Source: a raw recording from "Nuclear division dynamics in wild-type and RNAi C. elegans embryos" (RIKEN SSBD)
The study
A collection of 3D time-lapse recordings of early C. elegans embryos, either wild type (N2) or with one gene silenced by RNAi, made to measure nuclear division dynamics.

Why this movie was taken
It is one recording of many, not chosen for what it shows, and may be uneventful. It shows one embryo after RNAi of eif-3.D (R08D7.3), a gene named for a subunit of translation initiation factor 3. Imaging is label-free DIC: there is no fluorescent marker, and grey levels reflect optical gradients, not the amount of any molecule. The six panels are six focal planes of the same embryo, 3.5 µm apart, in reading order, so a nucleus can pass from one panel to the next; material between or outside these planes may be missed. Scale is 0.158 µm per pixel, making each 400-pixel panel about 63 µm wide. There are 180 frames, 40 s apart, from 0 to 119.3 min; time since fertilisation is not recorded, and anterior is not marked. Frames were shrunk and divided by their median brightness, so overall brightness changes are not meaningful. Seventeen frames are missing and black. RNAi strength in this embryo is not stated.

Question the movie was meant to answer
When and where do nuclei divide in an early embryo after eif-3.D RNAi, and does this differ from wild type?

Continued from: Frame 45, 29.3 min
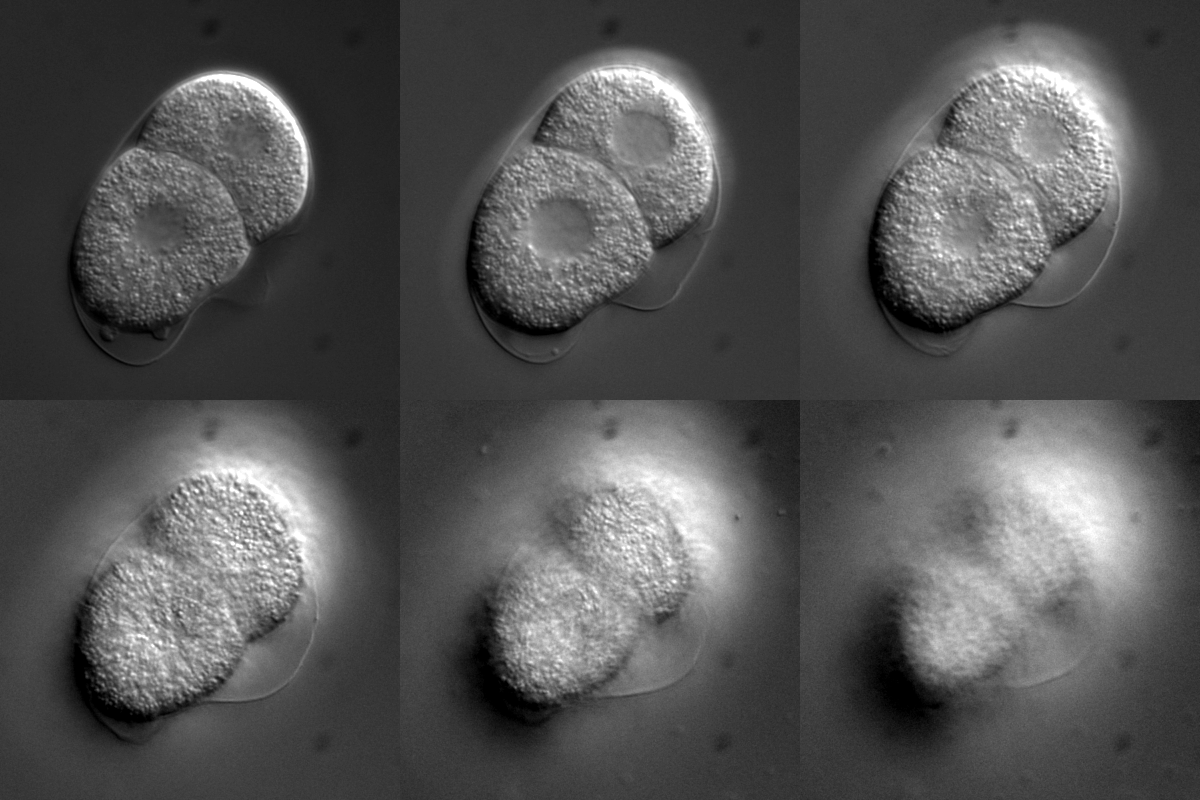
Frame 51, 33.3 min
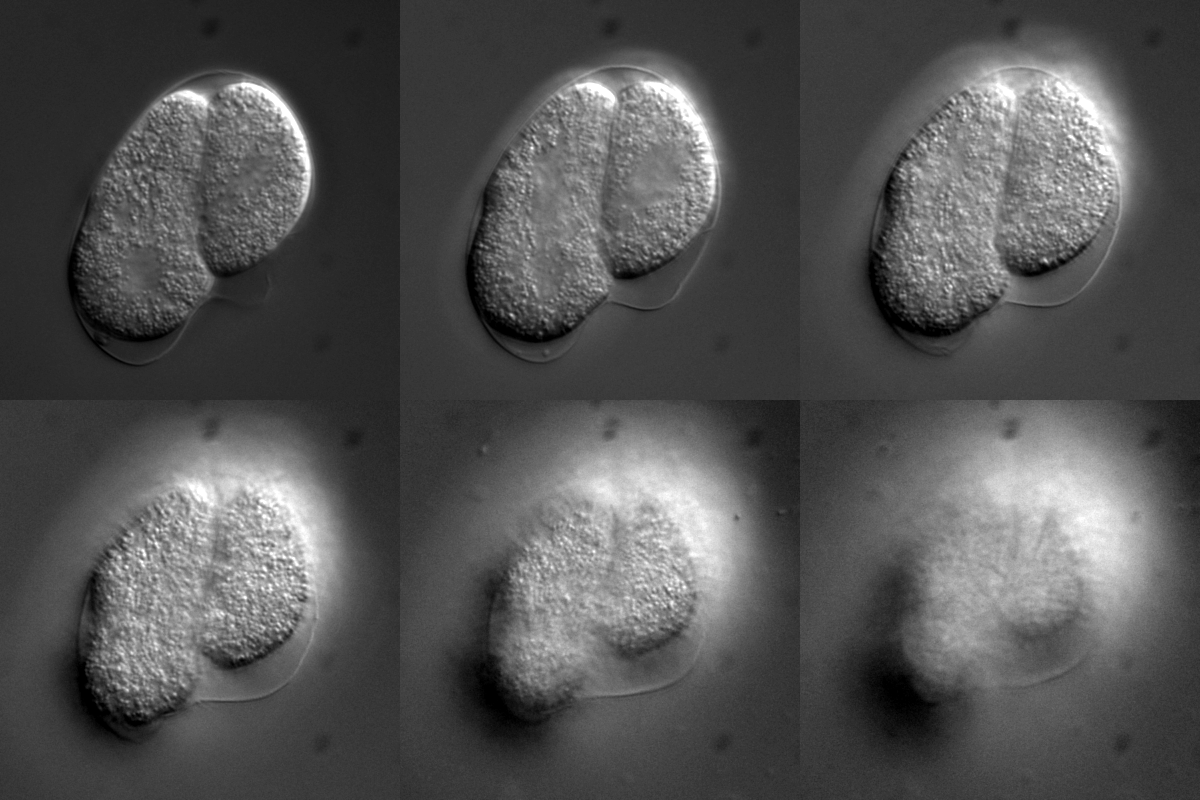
AB has gone through mitosis into anaphase, and P1 is now probably entering its own. AB's granule-free nuclear zone was still broad at 30.0 min but shrank and lost its edge by 30.7 min, fitting envelope breakdown; its softer outline before 29.3 min was therefore probably late prophase. AB stayed compact until 32.0 min, then elongated from about 29 to 40 µm within 1.3 min. Clear patches now lie along its new long axis, consistent with a separating spindle, though chromosomes are unresolved. No deep furrow is visible yet.

AB elongates alongside P1, across the axis of the first division, as in wild type, where AB's spindle starts transverse and then skews. Its growing end slides along P1's flank, swinging their boundary and shifting P1 into the envelope's empty bulge. The spindle elongating in a confined space was long thought to drive this skew, but work on wild type points to chiral, counter-rotating actomyosin flows in AB's cortex [PMC7394549]. This movie shows neither force directly. A wild-type embryo swings its AB–P1 boundary in the same way inside a normal shell, so the loose envelope is not needed for it.

P1's nuclear outline becomes vague and irregular by 32.7–33.3 min, suggesting breakdown roughly two to three minutes after AB's, so their asynchrony persists.

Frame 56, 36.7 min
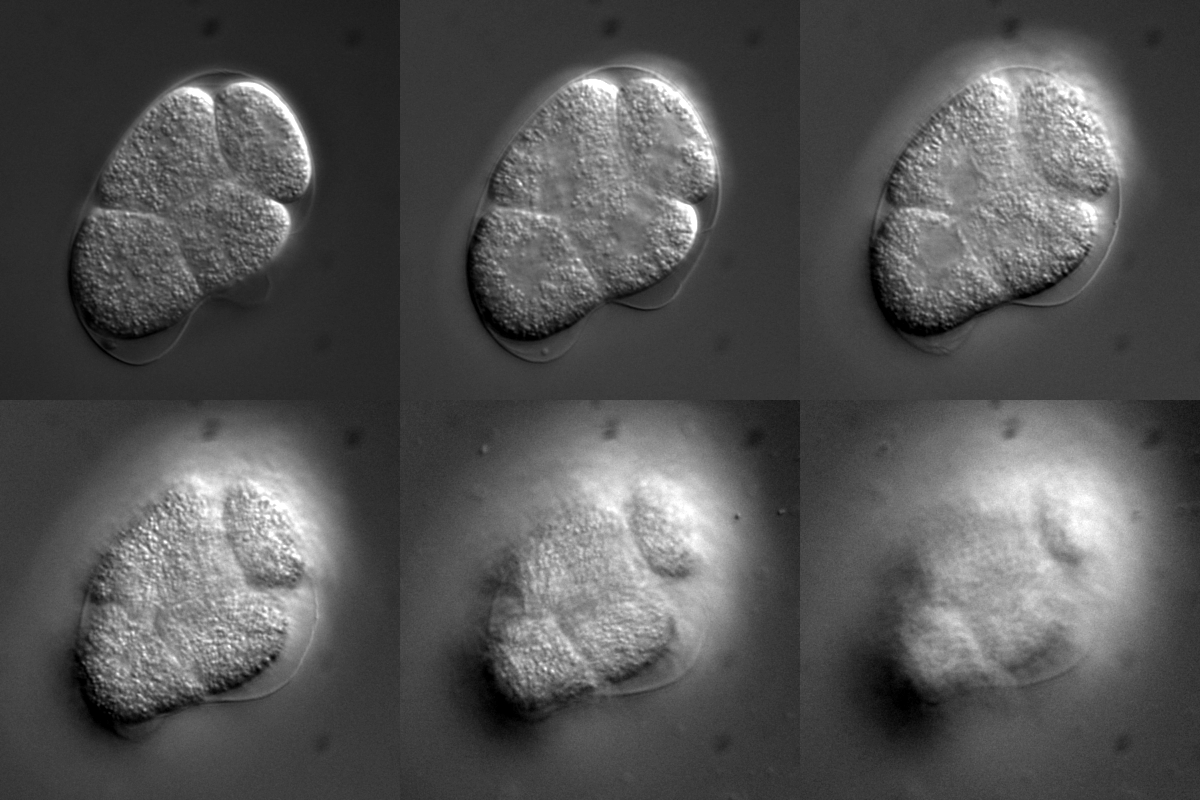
The embryo reaches about the four-cell stage as AB finishes cytokinesis and P1 follows. AB's furrow bites in from its outer flank by 34.0 min and crosses the cell by about 35.3 min, so its ring closed asymmetrically. Both AB daughters now show granule-free nuclei about 6–7 µm wide, fitting envelope reassembly.

P1 stretches from 34.0 to 35.3 min around an elongated clear zone, probably its anaphase spindle, then furrows from 36.0 min. AB therefore leads P1 by two minutes from furrow to furrow, the same lead as in a wild-type embryo filmed the same way, although full closure of P1's furrow is unconfirmed.

P1 elongates roughly parallel to the AB–P1 boundary. That is not a defect: in wild type too, AB's skew swings the boundary until P1 lies alongside it and stretches in the same direction. P1's inner daughter slides into the bulge beside one AB daughter, while the other AB daughter touches both P1 daughters. That contact pattern resembles the wild-type rhombus, making the inner daughter probably EMS and the apparently smaller outer one P2.

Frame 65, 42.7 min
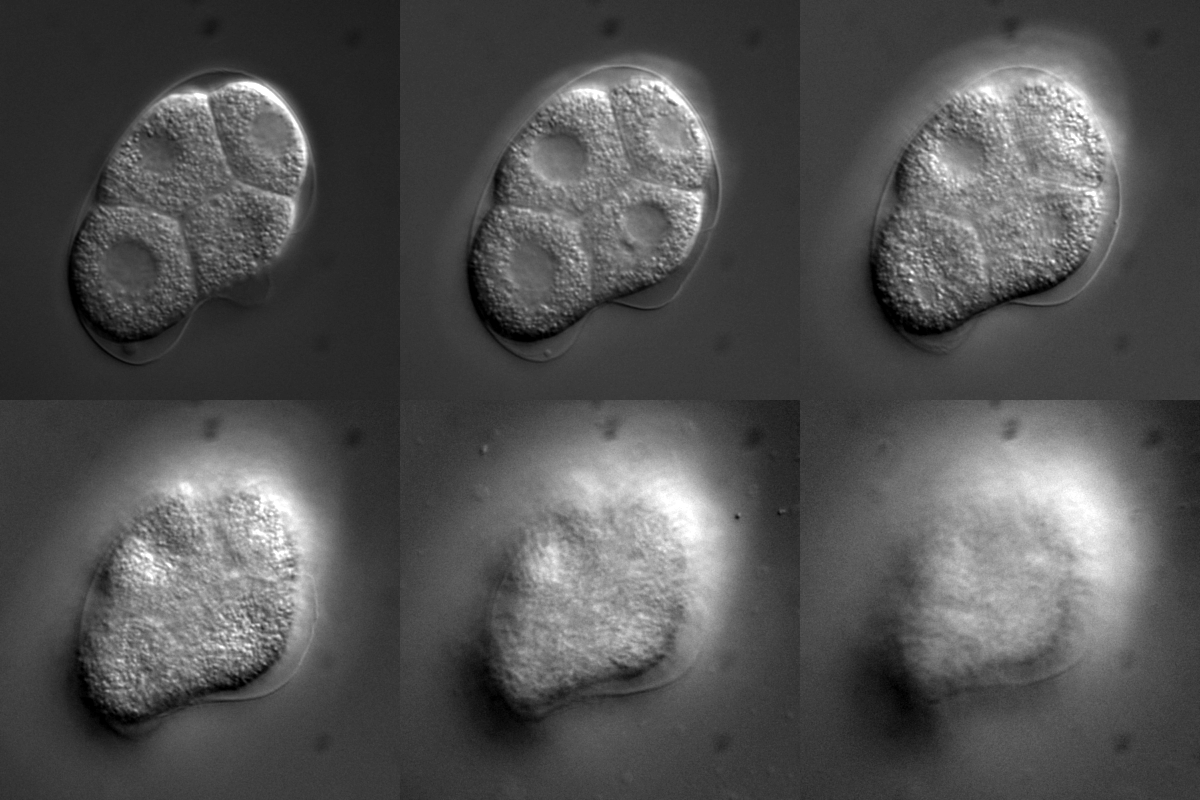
The embryo is now a four-cell embryo in interphase or early prophase, and P1's cytokinesis, uncertain at 36.7 min, is complete: a continuous boundary separates EMS from P2, and each has its own nucleus. The AB daughters' nuclei sharpen first, followed by those of P1's daughters at about 38.7–40.0 min, so the lineage asynchrony persists.

By 42.7 min the AB nuclei are about 9 µm wide, EMS's is about 7 µm and P2's looks smallest, although P2's is less sharply focused. Their later start and smaller cells probably both limit import-driven swelling. None has visibly entered mitosis.

The cells also press closer together. Grooves beside P2 persist until about 41.3 min, then largely close, leaving flatter contacts. Falling cortical tension after cytokinesis, along with cadherin adhesion, probably allows this. The ABa candidate's nucleus rises about 7 µm through the focal planes by 40.0 min, suggesting nuclear migration or the cell rolling within the loose envelope. The rhombus-like contacts remain.

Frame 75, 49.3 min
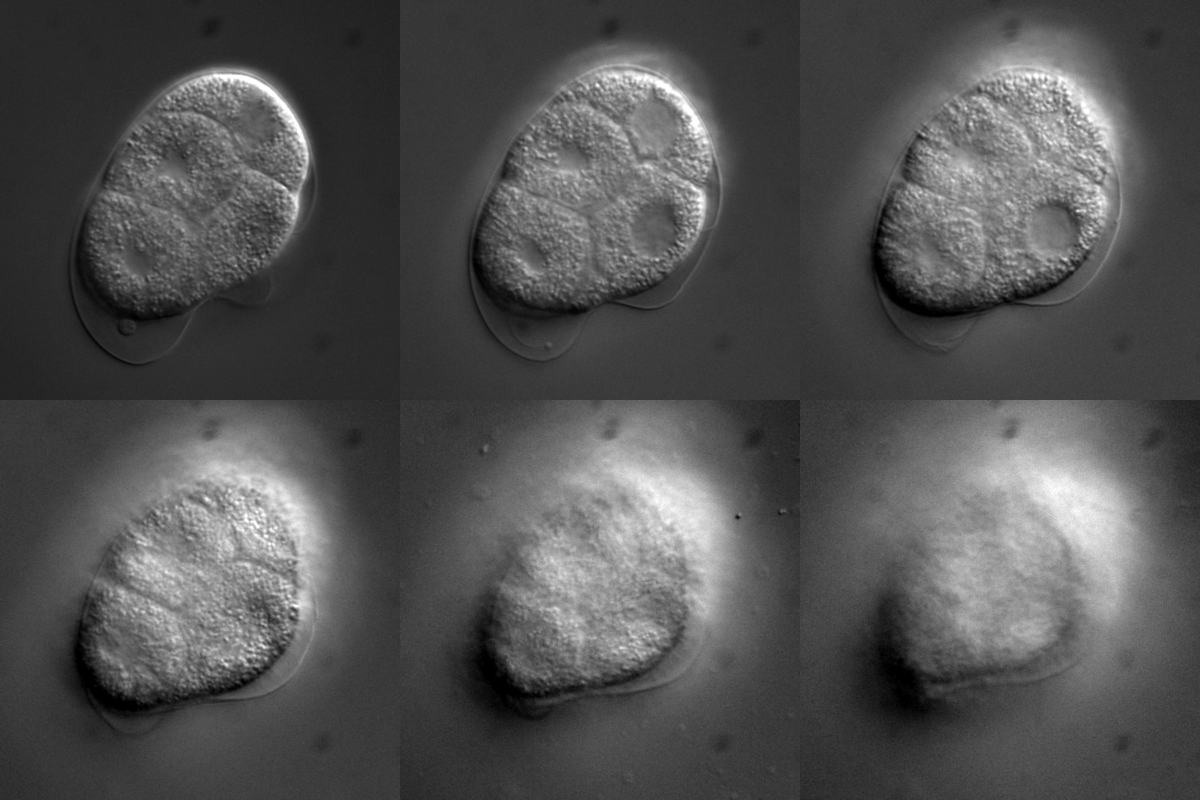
The two AB daughters have entered mitosis together, ahead of EMS and P2, so the lineage asynchrony carries into the next round. Their nuclei are still broad and granule-free at 46.0 min, then shrink and lose their outlines by about 47.3–48.0 min, fitting near-synchronous envelope breakdown. Small clear zones remain at 49.3 min, probably spindle regions, but the stage is uncertain and no furrow is visible. EMS and P2 keep clear-edged nuclei, now about 8 µm wide.

AB broke down its nucleus at about 30.7 min, so this cycle took about 17 minutes, much like the previous one. Mitotic cyclins normally need resynthesis each cycle, so translation is probably sufficient despite the RNAi, whose strength is unknown.

ABp has rounded into P2, curving their boundary, probably through mitotic cortical tension. ABa shortens by roughly 4 µm, leaving the envelope's lobe, and broadens sideways. Rounding or early spindle elongation could explain this.

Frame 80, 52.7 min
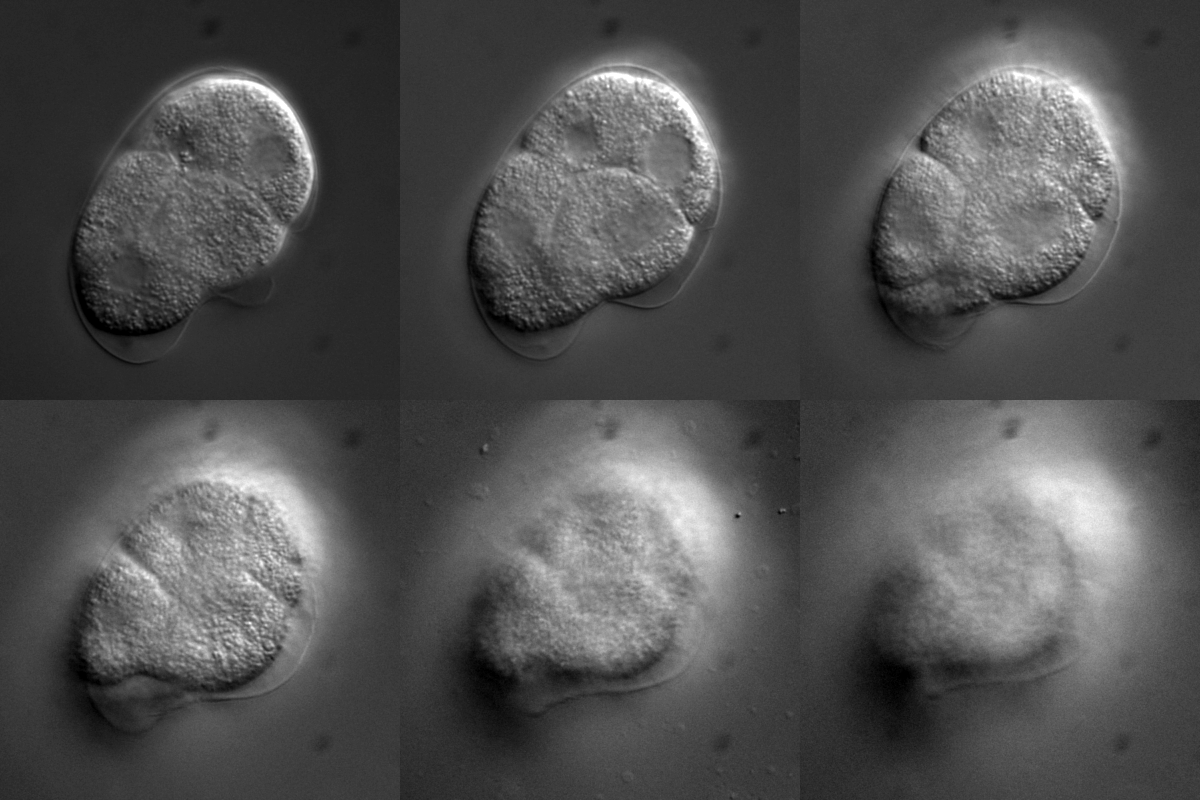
The AB daughters have progressed into anaphase and probably cytokinesis, while EMS now enters mitosis and P2 waits. ABa's granule-free area resolves into two patches, one near the lobe in the uppermost plane and the other about two planes deeper on the flank. A crease between them is probably its cleavage furrow, with closure unconfirmed. ABp spreads in the deeper planes beside P2, leaving a smaller clear patch above, but I cannot resolve its furrow.

With the four-cell rhombus lying flat, depth should correspond to left–right, so ABa's partly depth-directed division fits the skewed, left–right AB divisions of wild type. The deep groove between ABa and ABp probably reflects mitotic tension loosening their contact.

EMS keeps a crisp nucleus until 50.7 min. Its outline then softens into a broad zone as the cell rounds toward ABp, fitting late prophase or envelope breakdown, about four minutes after the AB cells. P2's nucleus remains defined, so the lineage order persists.

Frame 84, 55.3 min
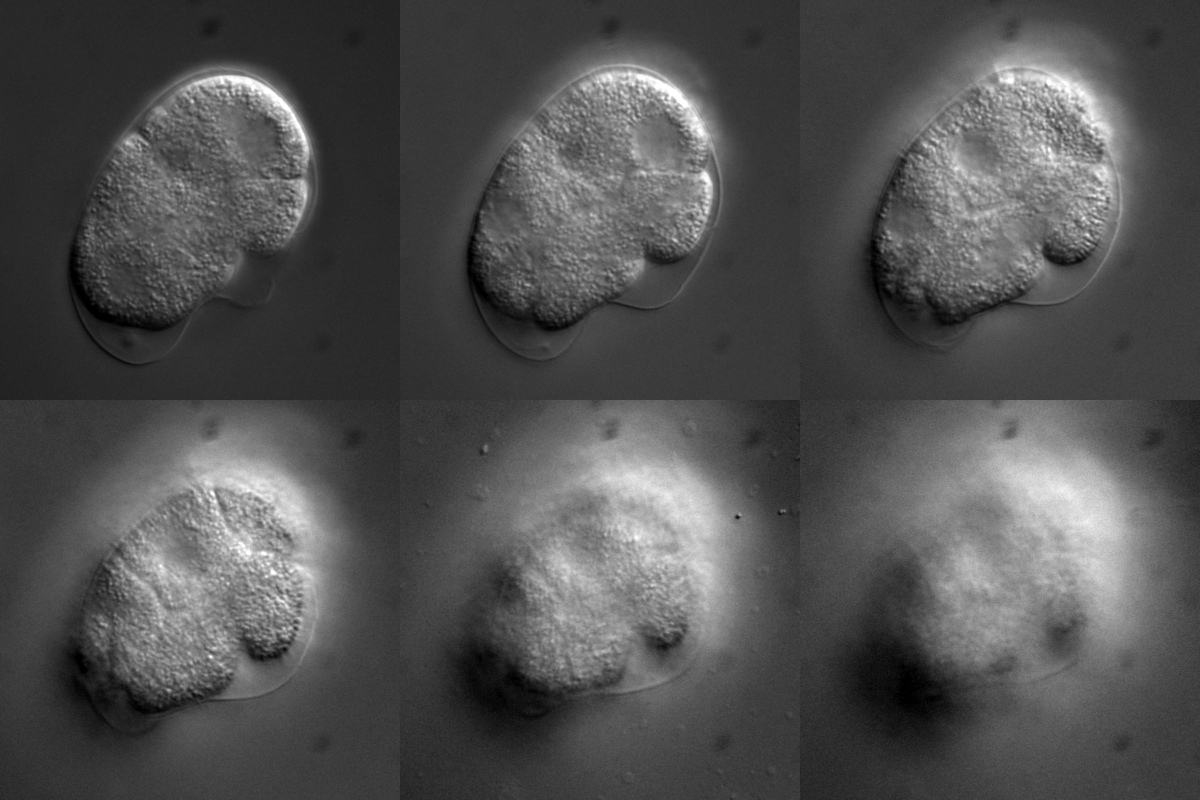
EMS has gone through anaphase and is now in cytokinesis, while P2 still waits. EMS's rounded boundary with ABp fades as the cell lengthens by 54.0 min. Its free flank, facing the empty bulge, dents by 54.7 min, and within another 40 s a deep cleft sets off a rounded lobe beside P2 in several planes. Furrowing thus follows nuclear softening by about three to four minutes. The inner edge is indistinct, so closure is unconfirmed.

The lobe touching P2 is presumably E, and the remaining cytoplasm toward ABa is MS. In wild type, Wnt and Src signals from P2 align this spindle and specify endoderm. The division direction fits, but fate cannot be read here.

The groove between the AB cells largely closes, probably as mitotic tension falls and their daughters re-adhere. Clear patches persist there, but I cannot count all four nuclei. A notch at the lobe end may be MS pressing against an ABa daughter rather than a furrow. P2's nucleus stays clear-edged, preserving the order AB, EMS, P2.

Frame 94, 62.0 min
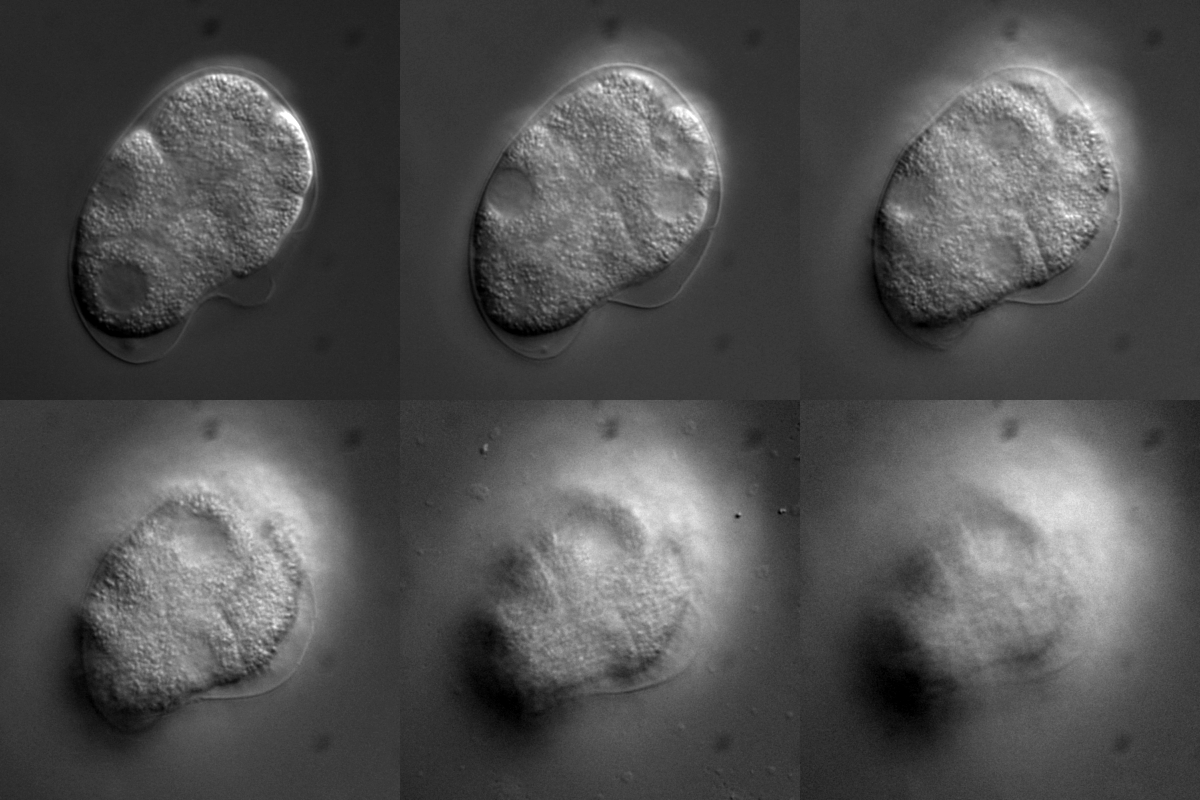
The embryo is finishing its third round of division, with P2 the last cell to enter mitosis. P2's clear-edged nucleus gives way to a vague, elongated clear zone by 56.7–57.3 min, probably its spindle. By 60.0 min creases cross this region, and a small cell with a nucleus about 4 µm wide then sharpens beside E. It is probably P3, since P2 divides unequally and P3 normally lies next to E. C's nucleus is not identifiable, so the expected eight cells cannot be confirmed.

EMS's cytokinesis now appears complete: by 56.7 min a continuous boundary isolates rounded E, which has its own nucleus by 60.0 min. E then flattens against its neighbours and the cleft beside MS largely closes, probably through falling cortical tension and renewed adhesion.

AB descendants rebuild sharp, swelling nuclei: one near the lobe, one on the flank and a large one deeper. The lobe-end notch vanished by 56.7 min, favouring a transient deformation. The order AB, EMS, P2 has therefore survived the RNAi.

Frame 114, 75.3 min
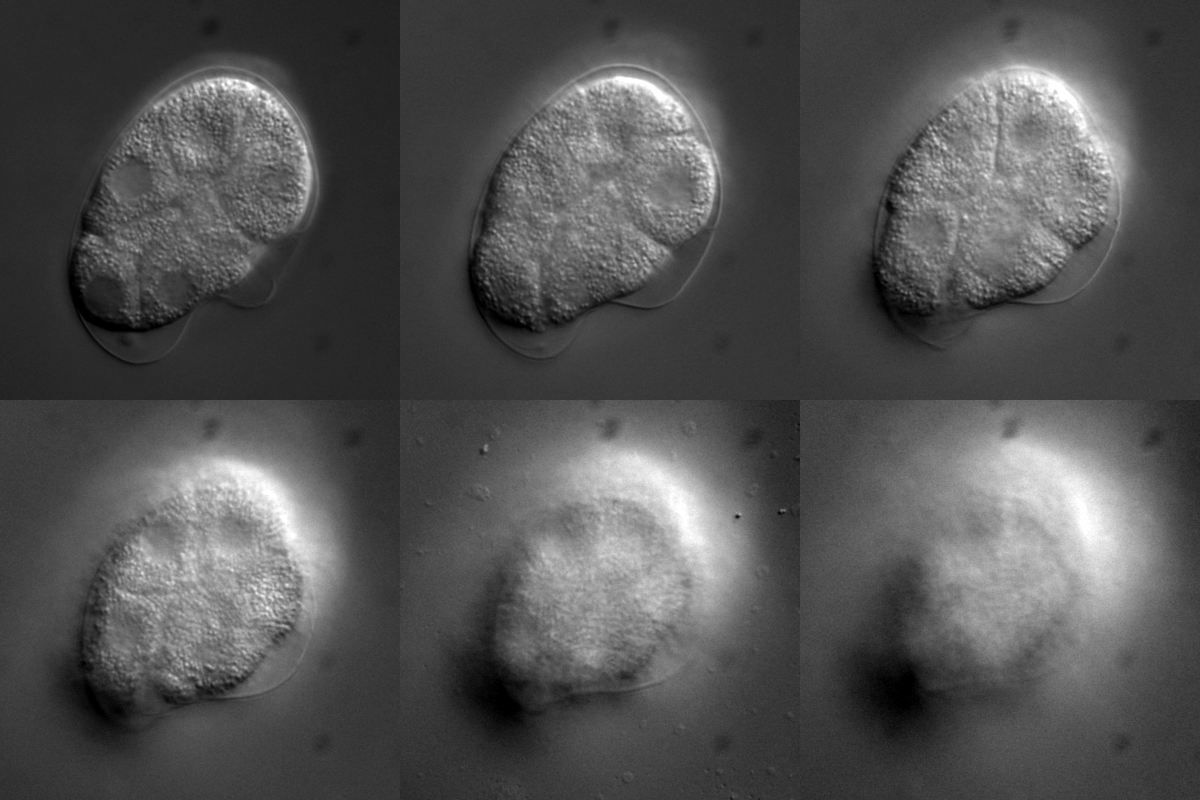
The AB lineage has gone through its next mitosis, while E and MS held back, and MS now appears to be starting its own. At 64.0 min the AB descendants near the lobe and deep at the posterior end still have large, round nuclei. By 66.6 min the posterior nucleus has given way to an elongated clear zone, probably a spindle, and the lobe-end cell has a softened nuclear outline and a flattened border. By 69.3 min notches cut into the free surfaces of both the lobe-end and the posterior cell, about three minutes after breakdown, as in the earlier AB divisions. By 72.7–75.3 min two nuclei lie either side of a new boundary at the lobe end, and a similar boundary separates two posterior nuclei. The flank cell probably divided in depth, leaving one nucleus high and one two planes deeper, but I cannot count all eight AB cells.

AB breakdowns are about 18–19 minutes apart, so the cycle has not obviously slowed. E keeps a defined nucleus, whereas MS's, still distinct at 73.3 min, is now a vague clear zone. MS before E matches wild type.

